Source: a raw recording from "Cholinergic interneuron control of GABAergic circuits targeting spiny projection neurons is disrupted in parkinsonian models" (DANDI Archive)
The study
The authors examine how striatal cholinergic interneurons, which release acetylcholine, act on GABAergic interneurons that regulate spiny projection neurons, and compare healthy mice with Parkinson's disease models.

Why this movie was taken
It is one of many repeated trials, collected to compare electrically evoked acetylcholine release between control and model mice; it was not chosen for what it shows and may be uneventful. This is a control male C57BL/6 mouse (mouse 1, slice 3, field 1, trial 1), 280 µm sagittal brain slice, two-photon imaging at 920 nm. GRAB-ACh3.0 is a membrane sensor that brightens when it binds extracellular acetylcholine. Left: fluorescence, fixed contrast. Right: dF/F against the 3 s before the pulse, from -20% (black) to +150% (white). One electrical pulse is logged at 4.95 s, from a bipolar electrode outside the field. The clip runs 0 to 12.28 s, 240 frames (about 19.5 per s), cut from 283 raw frames. The disc is 50 µm across; corners and central dot are unscanned. Frames are smoothed in time and space; fine flicker is photon noise. Motion and bleaching are not corrected. No cells are labelled, and any drug in the bath is not stated here.

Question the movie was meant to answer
Does sensor fluorescence change around a single electrical pulse in control striatum, and if so when, where and for how long?

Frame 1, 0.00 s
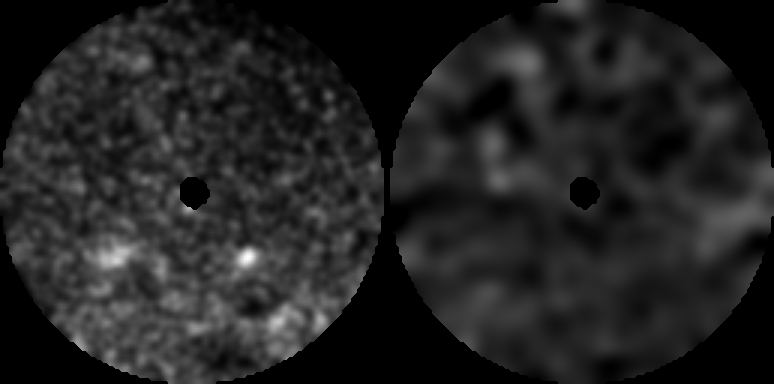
Striatal neuropil is at rest here, about 5 s before the pulse. Cholinergic interneurons are only 1–2% of striatal neurons, but each spreads a dense, branching axon, so a 50 µm patch like this probably contains many release sites from several cells. In slices these interneurons commonly fire spontaneously at a few spikes per second. The acetylcholine they release acts on nicotinic receptors of GABAergic interneurons and dopamine axons and on muscarinic receptors of spiny projection neurons, while acetylcholinesterase clears it quickly and muscarinic autoreceptors restrain further release.

GRAB-ACh3.0, built on a muscarinic receptor, reports acetylcholine reaching the membranes that carry it. The pulse should depolarise cholinergic axons directly, and perhaps other fibres, testing how much transmitter they release and how long it lasts.

The sensor glows dimly and unevenly across the neuropil. The few bright spots are probably membrane rich in sensor or autofluorescent material, and the darker gaps may be cell bodies or fibre bundles with little sensor; brightness here does not map acetylcholine. The dF/F stays near baseline, with weak patches of the size that smoothed photon noise makes, so no release event can be identified. Steady ambient acetylcholine could still be present, because it would be absorbed into the baseline.

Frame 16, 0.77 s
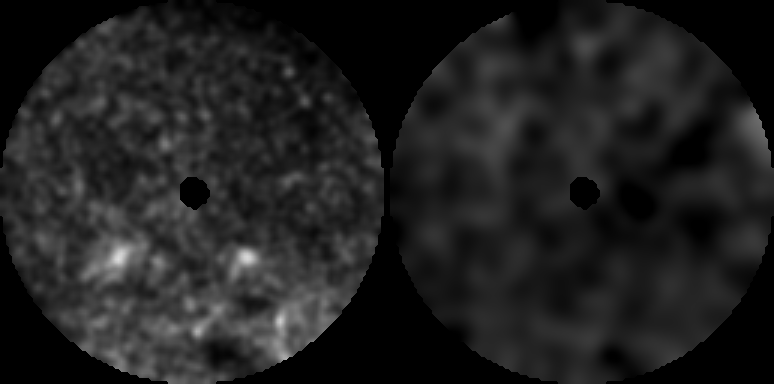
The cholinergic axons produce no detectable rise in acetylcholine over this first three-quarters of a second, and the neuropil stays at rest. The weak dF/F patches move from place to place between neighbouring frames. Even the brighter one at the edge of the field now, beside the dimmest neuropil where few photons make the ratio noisy, has no sustained rise and decay behind it. Mean fluorescence slips by about 4% from the start of the scan, and other recordings of this kind do much the same, so the slip is better read as bleaching or settling than as falling acetylcholine.

If the interneurons are firing at the few spikes per second common in slices, some should have fired in this time. Their unsynchronised spikes probably each release from scattered sites, and acetylcholinesterase removes the transmitter before it builds up across the patch. They may equally be silent, and this quiet record cannot separate the two.

The two bright spots and the dark gaps keep their places, which supports reading them as fixed structures, and the tissue has not visibly drifted.

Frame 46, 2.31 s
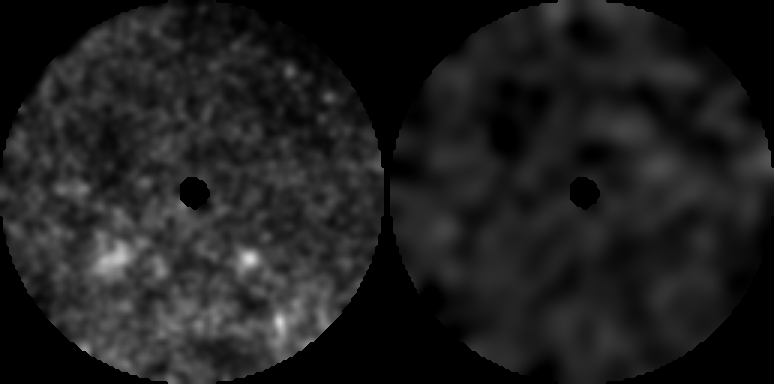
The neuropil stays at rest, with no detectable acetylcholine transient in the 1.5 s since the last note. Weak dF/F patches appear in one place and are gone from it about a quarter of a second later. The brighter patch at the field edge in the last note did not persist, which supports reading it as noise.

This stretch weighs against one kind of spontaneous activity. In other work, cholinergic interneurons can fire or pause together, and a synchronous volley large enough to release transmitter from many axons should have raised the sensor signal across the whole patch for several frames. No such rise occurs. Scattered single-cell release, too small or brief to exceed the photon noise, remains possible, as does silence.

The fluorescence also shows no obvious downward drift, and the bright structures hold their positions, so the baseline looks steady enough to reveal a sizeable response to the pulse, still about 2.6 s away.

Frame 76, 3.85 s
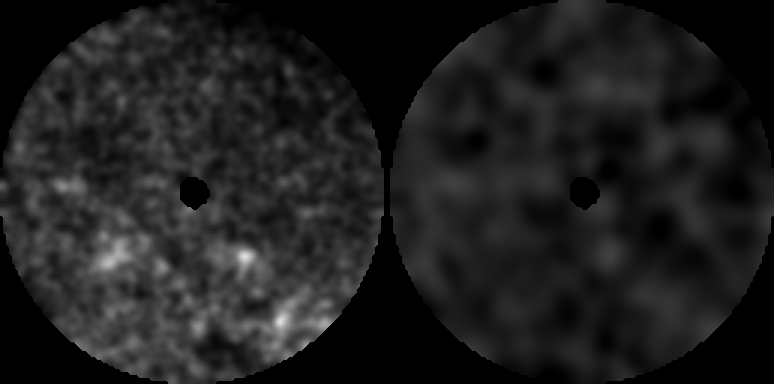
The cholinergic axons still produce no large acetylcholine rise, and the neuropil is essentially at rest with about 1.1 s to go before the pulse. One faint change stands a little above the flicker: GRAB-ACh3.0 lifts by about 3% over much of the patch from 3.24 to 3.34 s and is back at baseline by about 3.45 s. A few interneurons firing close together could do this, but so could a small fluctuation in light or focus, and the event is too weak to assign. The most compact dF/F patch, in the dim neuropil at about 2.8 s, is gone a quarter of a second later and is more likely photon noise.

This interval lies within the 3 s used as the baseline, so its average dF/F is held near zero partly by calculation, and steady release from tonic firing would not show. A large field-wide surge would still stand out, and none does. The pulse should therefore meet terminals with no strong recent synchronous release, although tonic firing could still be partly depleting vesicles or engaging muscarinic autoreceptors.

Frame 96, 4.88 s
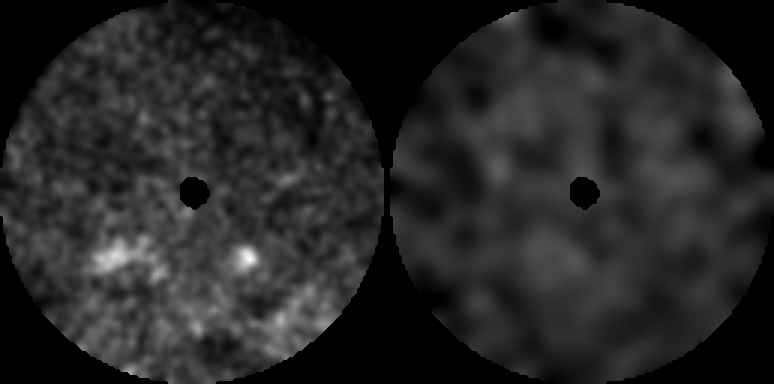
The cholinergic axons stay without a detectable release event through about 4.7 s: the small dF/F patches keep changing place, and the brightest, in the dim neuropil at 4.21 s, is gone by 4.37 s.

In the current frame, nominally 0.07 s before the pulse, the sensor looks slightly brighter over much of the patch, most evenly through its middle. This differs from the earlier isolated flecks, but it is faint and seen in one frame only. Acetylcholine cannot respond to a pulse that has not arrived, so the likeliest reading is that smoothing over time has mixed in the first light from just after the pulse. A chance fluctuation or a small spontaneous synchronous release is also possible.

The next frames should decide: evoked release should climb steeply across the neuropil, whereas noise should vanish. Until then, this frame should not be used to time release onset.

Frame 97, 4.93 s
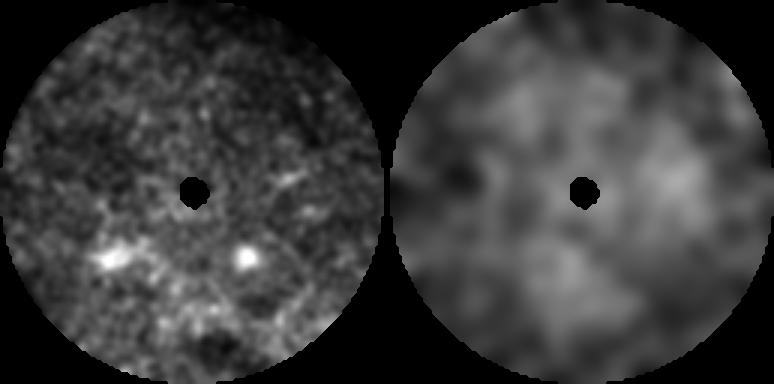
The cholinergic axons are now most likely releasing acetylcholine in response to the pulse. GRAB-ACh3.0 brightens across most of the patch within one frame, by about 50% above baseline through the middle and 37% on average, far beyond the earlier flicker. This supports reading the faint rise in the last note as the smoothed leading edge of this response. The label still falls 0.02 s before the pulse, but smoothing and the roughly 50 ms frame blur the onset, so latency cannot be measured.

Such a broad, nearly simultaneous rise suggests many terminals firing together: the pulse probably depolarises their axons, calcium enters and vesicles fuse within milliseconds. Release sites in striatum are thought to lie only about 2 µm apart [PMC10611775], so many of them fit in this patch. The middle is well ahead of the rim, which has risen only about 20%. The same lead appears in other recordings of this kind, including a model mouse, so it probably reflects the order in which the disc is scanned within a frame, not release that starts in the middle and spreads.

The two bright structures also brighten, by about 30–45%, so they carry responsive sensor rather than autofluorescence alone.

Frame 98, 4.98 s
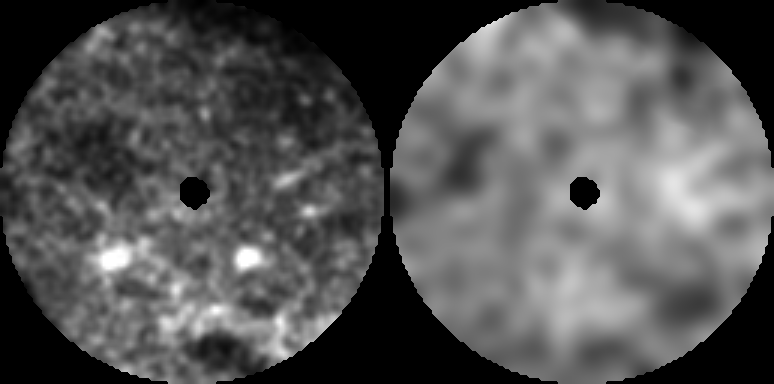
The evoked acetylcholine response is still growing and now fills nearly all the neuropil. GRAB-ACh3.0 rises from about 37% to 69% above baseline on average, with the middle near 75% and one area to the side of the centre near 115%. The label is now 0.03 s after the pulse, consistent with synchronous release from many cholinergic terminals. Free acetylcholine may already be falling, since acetylcholinesterase works within milliseconds; the sensor's binding and the smoothing would both stretch the rise.

The rim has now risen to about 60%, nearly catching the middle, as expected if its lag came from the scan order rather than from poor release. The strongest area was also the strongest one frame earlier, and a weak area on the opposite side has stayed weak. This may mean uneven release or clearance, but smoothing shares photons between these frames, so they are not independent evidence. A cell body or fibre bundle with little responsive sensor could also explain the weak area, as unresponsive background light would dilute its dF/F.

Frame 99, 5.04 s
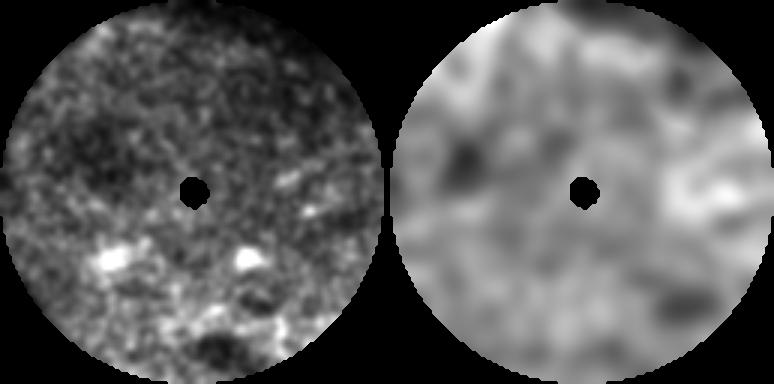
The evoked response reaches its top about 0.09 s after the pulse, at about 77% above baseline on average. The middle of the patch has already eased from about 75% to 70%, while the rim has risen to about 78%, so the two are now level and the delay between them probably came from the scan order. The strong side area holds near 115% and now reaches the rim. The steep phase spans only two or three frames, as expected if one brief volley released most of the acetylcholine. Acetylcholinesterase has probably cut free transmitter already, while GRAB-ACh3.0 stays bright until it unbinds.

No sign of outward diffusion is needed to explain the rim.

Two compact weak areas persist. The weaker lies at the edge of the broad dark gap in the resting fluorescence, and the gap itself rises less than its surroundings (about 45% against 70%), which favours a cell body or fibre bundle with little responsive sensor. The other is brighter than its surroundings at rest yet rises only about 20%, so it probably holds fluorescence that cannot respond, such as autofluorescence or sensor inside a cell, rather than marking poor release.

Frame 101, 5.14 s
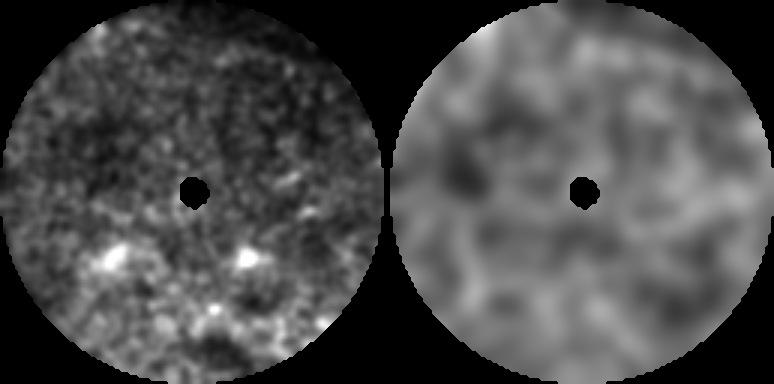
The evoked response has passed its peak, and the sensor is now losing acetylcholine. By about 0.19 s after the pulse, GRAB-ACh3.0 has dropped from about 77% to 56% above baseline on average, so the levelling off in the last note was a brief peak rather than a plateau. The fall occurs across the neuropil without a retreating front. This fits acetylcholinesterase working throughout the tissue, with bound transmitter then leaving the sensor. Slower clearance or a little continuing release could also be shaping the fall.

The strong side area falls too, from about 115% to 80%, but stays well above the roughly 55% of the rest of the patch. It has held that lead in frames far enough apart not to share smoothed photons, so it is more than noise: either terminals there release more, or membrane there carries more responsive sensor. In the raw fluorescence, small points and thin processes inside it have brightened, which fits neurites or varicosities bearing the sensor. Both weak areas persist, supporting structures poor in responsive sensor.

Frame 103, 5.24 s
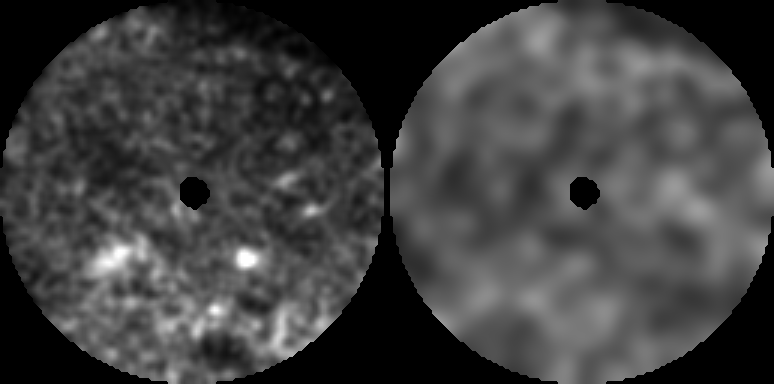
Acetylcholine is still leaving the sensor across the patch about 0.29 s after the pulse. GRAB-ACh3.0 drops from about 56% to 42% above baseline over two frames, so the response is near half its peak, which it passes about a quarter of a second after cresting. No second rise interrupts the fall, giving no sign of another large synchronous volley. Sensor unbinding cannot be the whole of this pace: in other recordings of this kind from other mice, the same sensor reaches half its peak in about 0.15 s. Here free acetylcholine is probably being cleared more slowly, or some terminals are still releasing.

The weak area beside the dark gap changes little while its surroundings fall toward it. That is expected of a cell body or fibre bundle with little responsive sensor, which gave only a small response and has little to lose.

The strong neuropil to the side of the centre remains near 60% while the rest is near 40%. It is falling by a similar fraction, which points to more release or more responsive sensor there, not to slower clearance.

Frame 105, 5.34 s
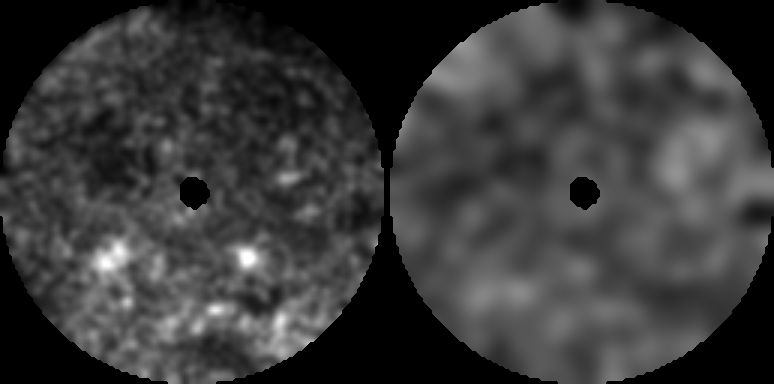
Acetylcholine keeps leaving the sensor about 0.39 s after the pulse, but more slowly. GRAB-ACh3.0 falls from about 42% to 34% above baseline, a loss of about a fifth, compared with about a quarter in each of the two previous tenths of a second. The time constant has therefore lengthened from about 0.33 s to nearly 0.5 s. Transmitter leaving the sensor at one fixed rate would lose the same fraction each time, so something else is contributing: a residue of free acetylcholine awaiting acetylcholinesterase, or weak release continuing after the first volley. Cholinergic axons driven again by circuit activity are one possible source.

The neuropil to one side of the centre still holds about 50% against 33% elsewhere. The same area has led since the onset, although its finest details flicker, so it is probably a real patch of stronger release or richer sensor. No new field-wide rise appears, so there is still no second large volley.

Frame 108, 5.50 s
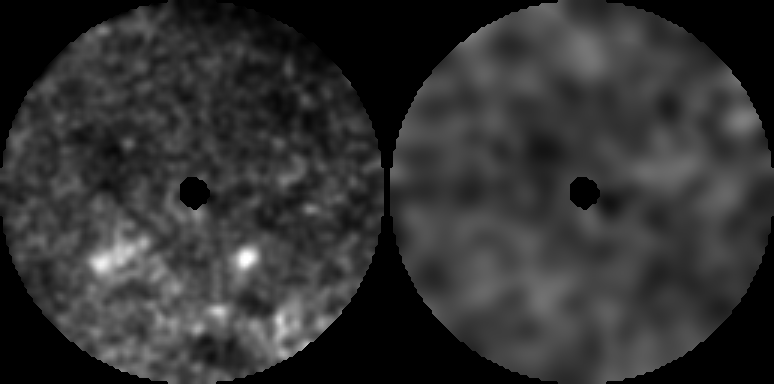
Acetylcholine is still coming off the sensor about 0.55 s after the pulse. GRAB-ACh3.0 falls from about 34% to 24% above baseline on average, still a slow stretch at first, with the pace picking up again at the end. The signal is therefore held slightly above a single steady decay through about 5.2–5.5 s, as weak continuing release or slow clearance of free acetylcholine would do. The effect is small enough that noise could add to it, and no new field-wide rise marks a second synchronous volley.

The stronger neuropil to one side of the centre falls from about 50% to 34%, roughly in step with the rest, and still leads it. Its outline bends into an arc and breaks up as the signal nears the noise. The weak area beside the dark gap barely stands out, as expected when responsive neuropil falls toward a structure that responded little. Most of the patch remains above rest, so recovery is incomplete.

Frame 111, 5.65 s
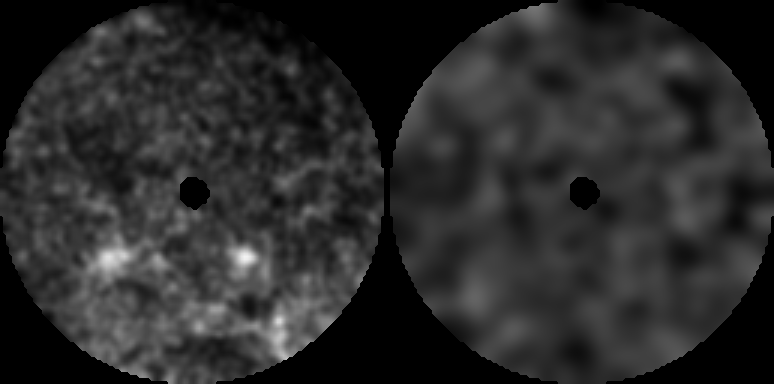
The sensor keeps losing acetylcholine about 0.70 s after the pulse, bringing the neuropil closer to rest. GRAB-ACh3.0 falls from about 24% to 14% above baseline, a loss of about two-fifths, clearly faster than the loss of under a third over the previous 0.15 s. The decay thus has a faint shoulder instead of slowing steadily. A brief release followed by a small, longer-lasting tail of free acetylcholine that has now ended would explain it, although the difference is only a few percent and noise contributes.

Some spots, mainly in the dimmer neuropil toward the rim, now touch baseline, but they change shape from frame to frame. They are better read as noise than as places that cleared first. The strong area to one side of the centre has fallen to about 18%, close to its surroundings, so it did not hold acetylcholine longer than they did.

The two bright structures also dim in the raw fluorescence, consistent with the earlier evidence that they carry responsive sensor.

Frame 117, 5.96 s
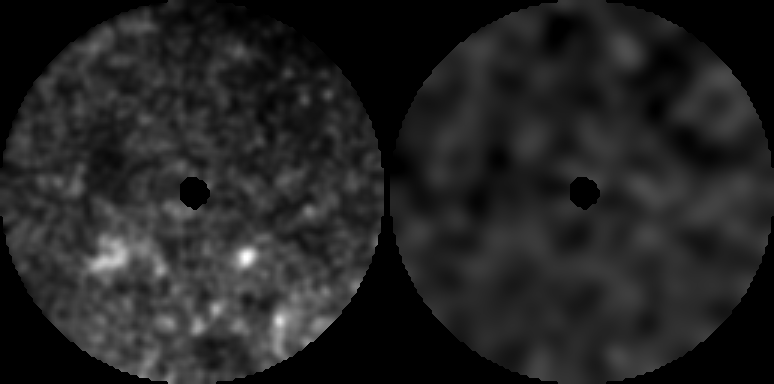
The sensor has now released most of its bound acetylcholine, and about 1.0 s after the pulse the neuropil is close to rest. GRAB-ACh3.0 falls from about 14% to about 5% above baseline over most of the patch. The visible response to one pulse therefore lasts about a second. Free acetylcholine probably fell ahead of the sensor signal, although a low residue would be hidden in this tail.

Patches toward one side of the rim brighten, curl into rings and vanish within a few frames, while neighbouring spots dip below baseline. They lie in dim neuropil and keep no fixed place, so they are better read as noise than as release. No field-wide rise suggests a rebound volley.

The two bright structures are also nearing their resting level, at about 10% above it. Having risen and fallen with the neuropil, they carry responsive sensor on or around them.

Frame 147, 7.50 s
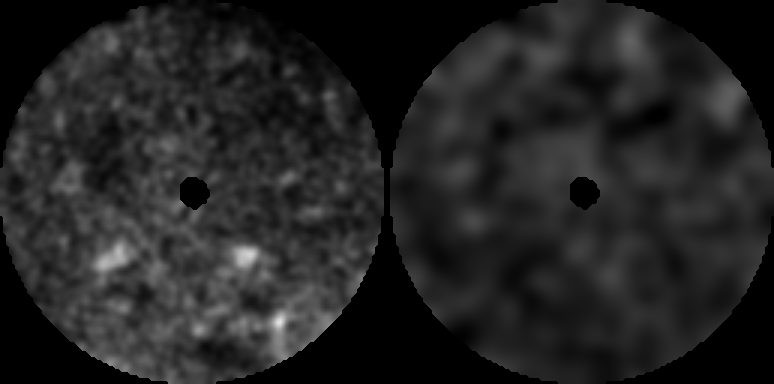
The evoked response ends, and then the neuropil begins a second, much smaller rise. GRAB-ACh3.0 is indistinguishable from baseline by about 1.2 s after the pulse and stays within about 2% of it until 6.8 s. From about 6.9 s it lifts again, and from 7.1 s to the current frame it sits about 5% above baseline across all parts of the patch. Single patches flicker, but this average over the whole field is several times its usual scatter.

The slow, shallow climb does not look like another synchronous volley, which would jump within a frame or two. Interneurons resuming or raising their unsynchronised firing could add a little acetylcholine over a wide area, and that is a reasonable guess. The rise is so far fairly even over the patch, so a small change in laser light or focus cannot be excluded.

No sustained dip below baseline comes first. In other work, cholinergic interneurons can pause after synchronous activation, and a pause that removed substantial ambient acetylcholine might dim the sensor. The interneurons may not have paused, or their tonic release may be too low to detect.

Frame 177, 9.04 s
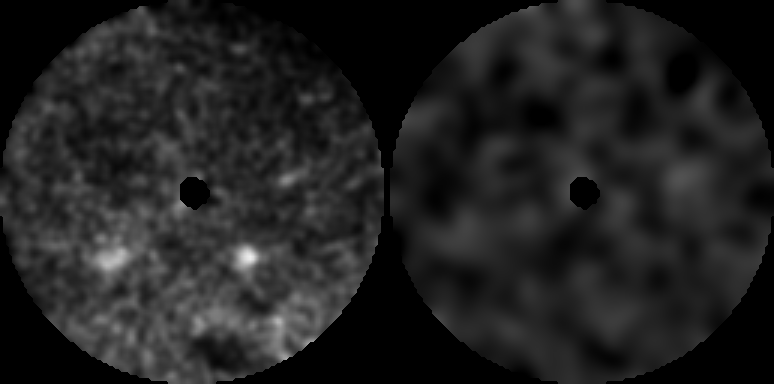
The small late rise peaks and slowly wanes, so the neuropil is not fully at rest from about 2.5 to 4.1 s after the pulse. GRAB-ACh3.0 reaches about 8% above baseline at 7.7 s, holds at roughly 5–7% until 8.5 s, and is down to about 2% by 9.04 s. Neuropil that responded most to the pulse now rises most, by about 10%, while the least responsive neuropil rises about 2%. Acetylcholine acting on responsive sensor would give this pattern, whereas a drift in laser power would brighten everything by the same fraction. The tissue does not shift sideways measurably, though a slight change of focus remains possible.

Low, unsynchronised release from several cholinergic axons, lasting about two seconds, is therefore the likeliest reading. It is about a tenth the size of the evoked response. Whether the pulse caused it or it is spontaneous cannot be told from one trial.

The strong area beside the centre takes part, averaging about 20% above baseline from 7.55 to 8.4 s. Fine processes within it brighten at different moments, as scattered axonal release would. Another patch beside the unscanned centre is raised at 8.02 s and persists, shifted slightly, a quarter of a second later.

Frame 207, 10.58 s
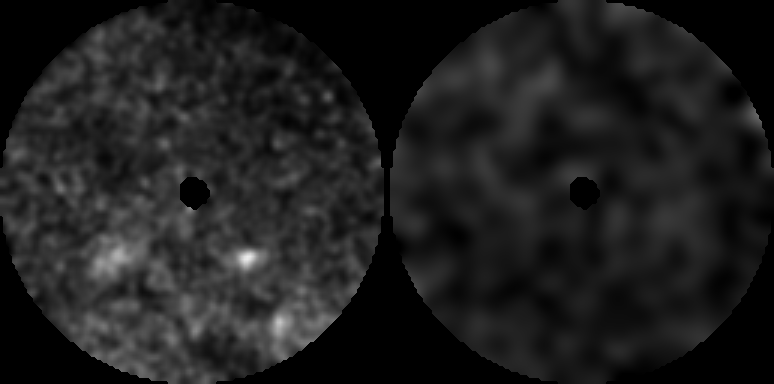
The late acetylcholine signal flickers up once more and then dies away. GRAB-ACh3.0 rises from about 2% to 6% above baseline by 9.3 s, is near 1% by 9.9 s, and drifts to about 2% below by 10.5 s. No large synchronous volley occurs.

The clearest local change lies beside the centre, in the same area that responded most strongly to the pulse. A spot there is already raised by about 35% at 9.04 s, reaches about 60% at 9.30 s and is back to about 20–35% over the next few tenths of a second. In the raw fluorescence two fine points, faint at rest and bright during the evoked response, light up again in place at 9.30 and 9.35 s. Recurrence at one fixed place makes local acetylcholine release, probably from a few spontaneously active terminals on or beside these processes, the favoured reading over photon noise.

One feature counts against a simple release event: the flash at the upper point fades within about 0.1 s, faster than the same point faded after the pulse. A brief shift bringing these sensor-rich processes into focus could have sharpened it. The lower, longer elevation around the flash is easier to explain as release.

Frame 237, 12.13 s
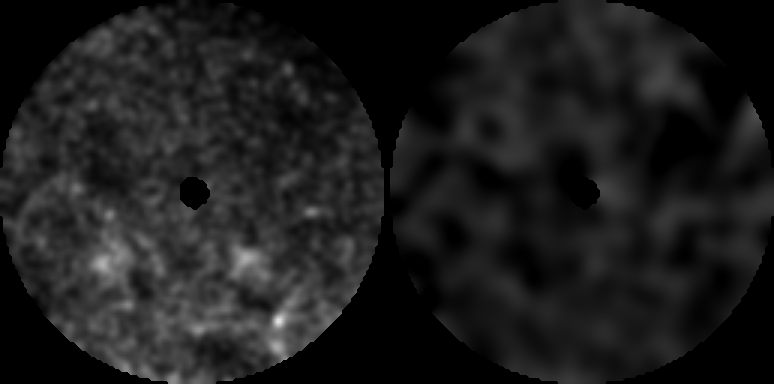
The neuropil is quiet again to about 7.2 s after the pulse, and the cholinergic axons show no late synchronous release. GRAB-ACh3.0 sags slowly to about 3–5% below the pre-pulse baseline over the whole patch. Other recordings of this kind end with a similar sag, so bleaching is likelier than a fall in ambient acetylcholine. Compact patches in the dimmer neuropil at 11.36 and 11.61 s are largely gone a quarter of a second later and are better read as noise.

A faint rise beside the unscanned centre at 11.87 and 12.13 s is no stronger than other flecks and is paired with a deep dip on the other side of the centre. The area that was strongest after the pulse stays near its baseline. In the current frame the compact bright structure is broader and about 20% dimmer, a spot near the rim is sharper, and a faint arc appears in the neuropil. This may be a slight shift in tissue or focus, or noise, so the final dips should not be read as falling acetylcholine.

Across this trial so far, one pulse gave one large field-wide response, rising within about 0.1 s and fading over about a second, followed from about 2 s after the pulse by a weak, slow rise that has now ended.

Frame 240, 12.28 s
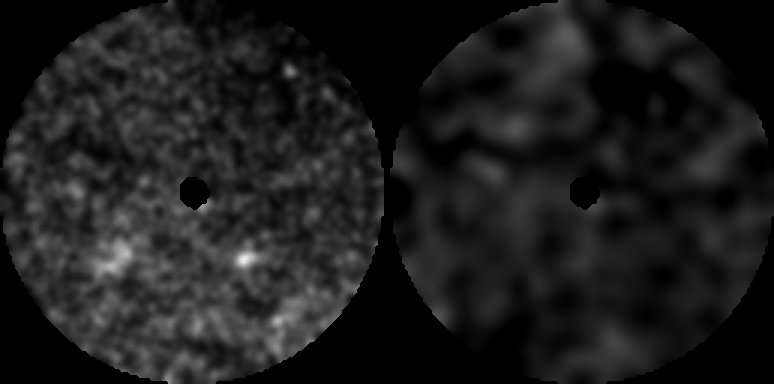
The neuropil ends the recording quiet, about 7.3 s after the pulse, with no further acetylcholine release that stands out from noise. GRAB-ACh3.0 stays about 3–4% below the pre-pulse baseline overall, as slow bleaching would leave it. The faint rise beside the unscanned centre fades within two or three frames, and the deepening dip near the rim lies in the dimmest neuropil and shifts between frames, so it is better read as noise than as a pause in tonic release.

Over the same frames the compact bright structure regains its tight shape while the arc and the sharp rim spot fade. Several structures changing and recovering together slightly favours a brief shift in tissue or focus over noise, and argues against lasting drift.

In this trial the terminals therefore gave one large field-wide response to one pulse, with a fast rise and a fall lasting about a second that probably combines sensor unbinding with slow clearance or some continuing release. A weak, slow rise, about a tenth as large, came and went between about 2 and 5 s after the pulse. Whether either the slow fall or the late rise is typical of control striatum needs the repeated trials.

